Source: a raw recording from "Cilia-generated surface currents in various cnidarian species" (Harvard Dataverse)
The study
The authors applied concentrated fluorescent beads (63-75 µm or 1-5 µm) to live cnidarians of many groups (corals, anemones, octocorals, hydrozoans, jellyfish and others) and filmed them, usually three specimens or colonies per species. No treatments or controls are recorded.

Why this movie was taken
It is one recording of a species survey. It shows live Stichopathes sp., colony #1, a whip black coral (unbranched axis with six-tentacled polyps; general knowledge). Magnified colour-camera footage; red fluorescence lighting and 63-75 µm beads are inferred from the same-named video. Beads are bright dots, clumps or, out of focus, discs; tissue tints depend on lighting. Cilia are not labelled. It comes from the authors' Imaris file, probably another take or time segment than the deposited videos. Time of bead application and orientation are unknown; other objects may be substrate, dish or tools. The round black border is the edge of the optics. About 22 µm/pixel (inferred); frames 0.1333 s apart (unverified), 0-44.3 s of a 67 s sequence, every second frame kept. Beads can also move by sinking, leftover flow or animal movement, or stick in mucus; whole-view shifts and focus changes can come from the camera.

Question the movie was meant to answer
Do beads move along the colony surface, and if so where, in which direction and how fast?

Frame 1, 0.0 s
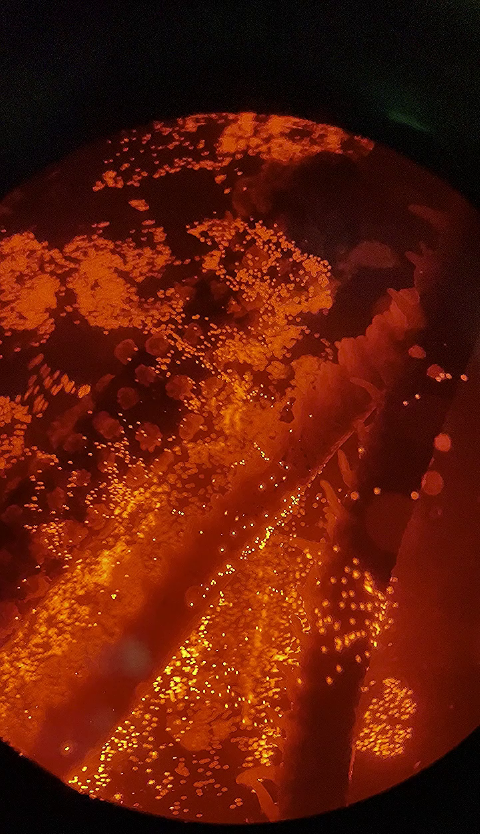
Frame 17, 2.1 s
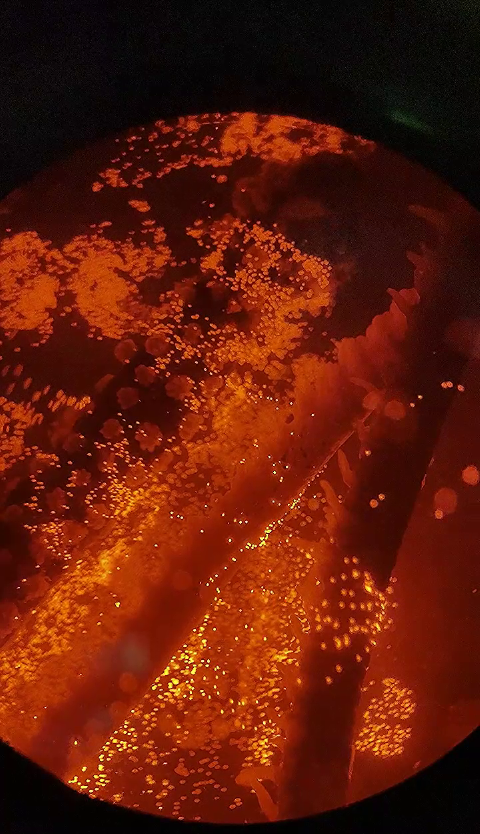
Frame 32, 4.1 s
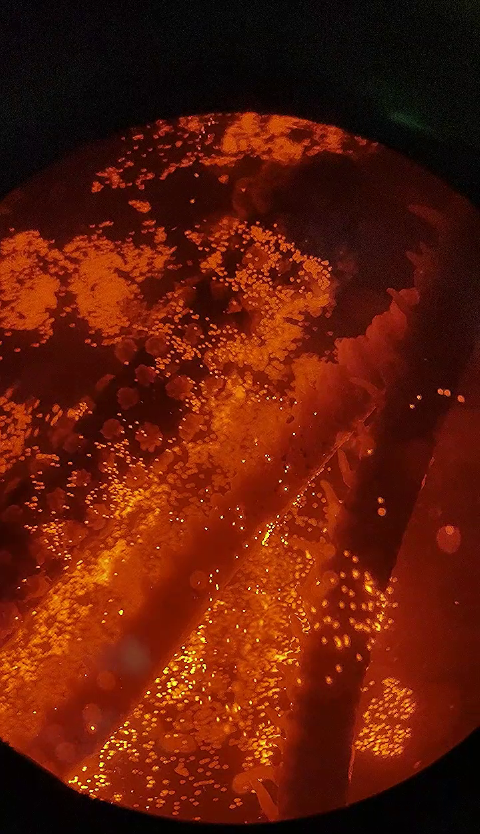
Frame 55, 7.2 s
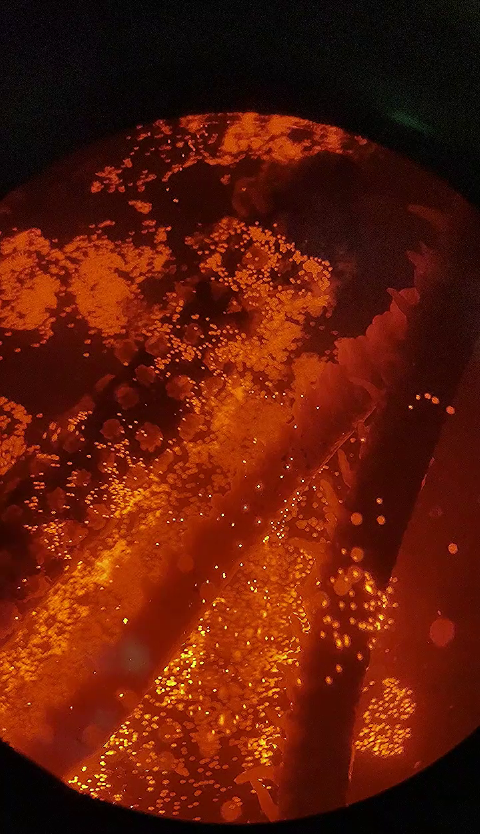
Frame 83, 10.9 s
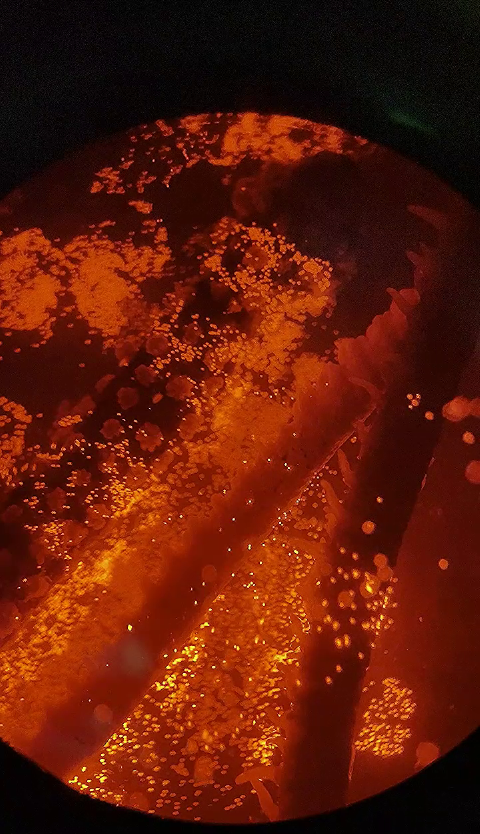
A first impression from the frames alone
Narrow edge stream keeps its direction and pace while a crossflow rises and turns. Beads on the tissue side of this edge go toward the convergence in every interval, with medians of 0.11-0.19 mm/s (inferred scale and timing). From about 25 s, bulk water starts to carry other beads over the strand toward the gap, reaching 0.3-0.4 mm/s. Motion falls to nothing and slightly reverses within about half a millimetre of the edge. A thin layer insulated from a faster, changing outer flow suggests an actively driven surface layer. It raises the question of how strong an ambient current must be before the stream fails.

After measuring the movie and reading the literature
Whip coral's edge stream ignores changing outer water
Beads touching the smooth side of a living whip black coral mostly keep moving one way along it while beads in the surrounding water change course, and in a second recording 26 of 27 did so while blurred beads beside them, probably at another height, drifted the opposite way.

What fails comes first. The finding's 'insulated layer' is not shown. In this movie the beads that cross the edge do so at 2.7-4.1 mm along it and are blurred, while the stream was measured at 5.7-9.1 mm with sharp beads. In the crossing stretch only 2 of 11 tracks run along the edge in the stream's direction. No arrested or dead whip was filmed, so the ciliary cause is untested here.

What is seen is a one-way file of beads on the smooth edge. At 5.5-10.2 mm along it, 80 of 95 unique moving tracks go toward the convergence, 21 of 32 after 25 s. At the best stretch, 5.5-7.5 mm, 56 of 61 do, with medians of 0.26, 0.15, 0.13 and 0.20 mm/s in successive quarters. So direction mostly holds, pace less so, and over the full edge after 25 s only 28 of 50 tracks agree. Motion is fast over the tissue rim, near zero at 0.4 mm and slightly reversed beyond, although settled beads and projection contribute. The scene itself is still. The crossflow is real, growing and turning before it reaches the strand near 28 s.

The useful test is the second take of the same colony, where the outer water drifts the other way. There 26 of 27 unique sharp rim beads still moved toward the convergence, while 17 of 17 moving beads 0.3-1 mm out went away. That meets the first reader's refutation test on bulk reversal: the stream did not reverse. But none of those outer beads was sharp, so the opposing water is probably at another height. The rim beads slowed with time, yet the counterflow did not measurably strengthen, so I withdraw my earlier link between the two.

Colonies #3 and #2 show the same one-way transport over the tissue (51/51 and 57/60), but colony #2 does not at the edge itself (8/15), and bulk drift shares the direction in both.

Ciliary drive remains the best explanation by inference and from print. The nearest paper reports ciliated tissue, 0.34 mm/s surface flow and strong upward flow on the polyp-free side of Stichopathes. The source paper reports stalk currents and a fast edge layer. Porites work shows ciliary flow surviving ambient current, with arrest controls. What is left as new is small: one colony, two takes, direction kept under different outer flow. A flume with stepped counterflow, side view for height, and vanadate arrest would decide whether the layer is shielded and where it stalls.

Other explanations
(1) Height mismatch: outer beads sit at another height, so persistence says nothing about insulation. Well supported: blur 3.9 v 2.3 px; no sharp moving gap bead in take 2. About 0.7 as the reason the two flows look independent; compatible with ciliary drive.
(2) Passive eddy in the V-shaped gap. For: return flow of -0.065 mm/s in the gap. Against: fastest motion is on the tissue and does not reverse when outer flow does, though an eddy below the outer flow cannot be fully excluded. About 0.12.
(3) Gravity sliding along a tilted whip: orientation unknown; neighbouring settled beads stay put. About 0.05.
(4) Mucus thread or bead crowding slowing and holding beads together: fits the take 2 deceleration (16/25 beads slower in their second half); needs a driver, so not exclusive.
(5) Camera drift: excluded (under 0.7 px).

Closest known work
PMC13319206 (opened, passages and a results section), nearest: Stichopathes sp. Same: ciliated coenosarc, 0.34 mm/s mean near-surface speed, strong upward flow to the tip on the polyp-free side; vanadate arrest verified by PIV. Differs: in what I read, no test of that stream against changing or opposing flow.
PMC13111671 (opened, passages), source paper: same stalk current and fast edge layer; no outer-flow comparison found.
PMC7200650 (opened, passages): Porites lutea. Same in kind: near-surface ciliary flow persists under ambient flow of 0.3-1.3 mm/s, shrinks from 500 to 200 um, and vanishes on arrest. Differs: vortices on a stony coral.
Left as new: only that a whip coral's edge stream kept its direction in two takes of one colony with different outer flow.

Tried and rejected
My earlier count of 66/70 rim tracks in take 2 is withdrawn: it counted the same track once per time third; the unique count is 26/27. My earlier claim that the stream slows because counterflow strengthens is withdrawn: unique gap tracks show no significant trend. Pooling all take 2 beads over the whole edge by distance gave no stream (+0.021 to -0.021 mm/s), because bulk beads at other heights project onto the edge. Over the one stretch from (180,555) to (262,440), any-sharpness selection still gives 27/28, falling to 22/26 if the line is moved 6 px gapward. Take 2 kymographs in the gap hold too few beads: peaks jump between -0.40 and +0.416 mm/s, the search limit; the rim peak goes +0.083, +0.050, 0 mm/s. Colonies #2 and #3 rejected as independence tests (shared drift and jitter). Large-spot bulk tracking was dominated by settled beads. Take 2 scale (about 25 um/px) is matched by eye.
Could processing create it? Projection: yes for the apparent contact of outer flow and stream, and partly for the velocity profile; not for the rim direction, seen in single tracks and kymographs. Averaging: pooling hides place differences. Excerpting: only 44 of 67 s of take 1 and 30 s of take 2 are seen. The moving-bead filter raises speeds (0.133 v 0.013 mm/s).

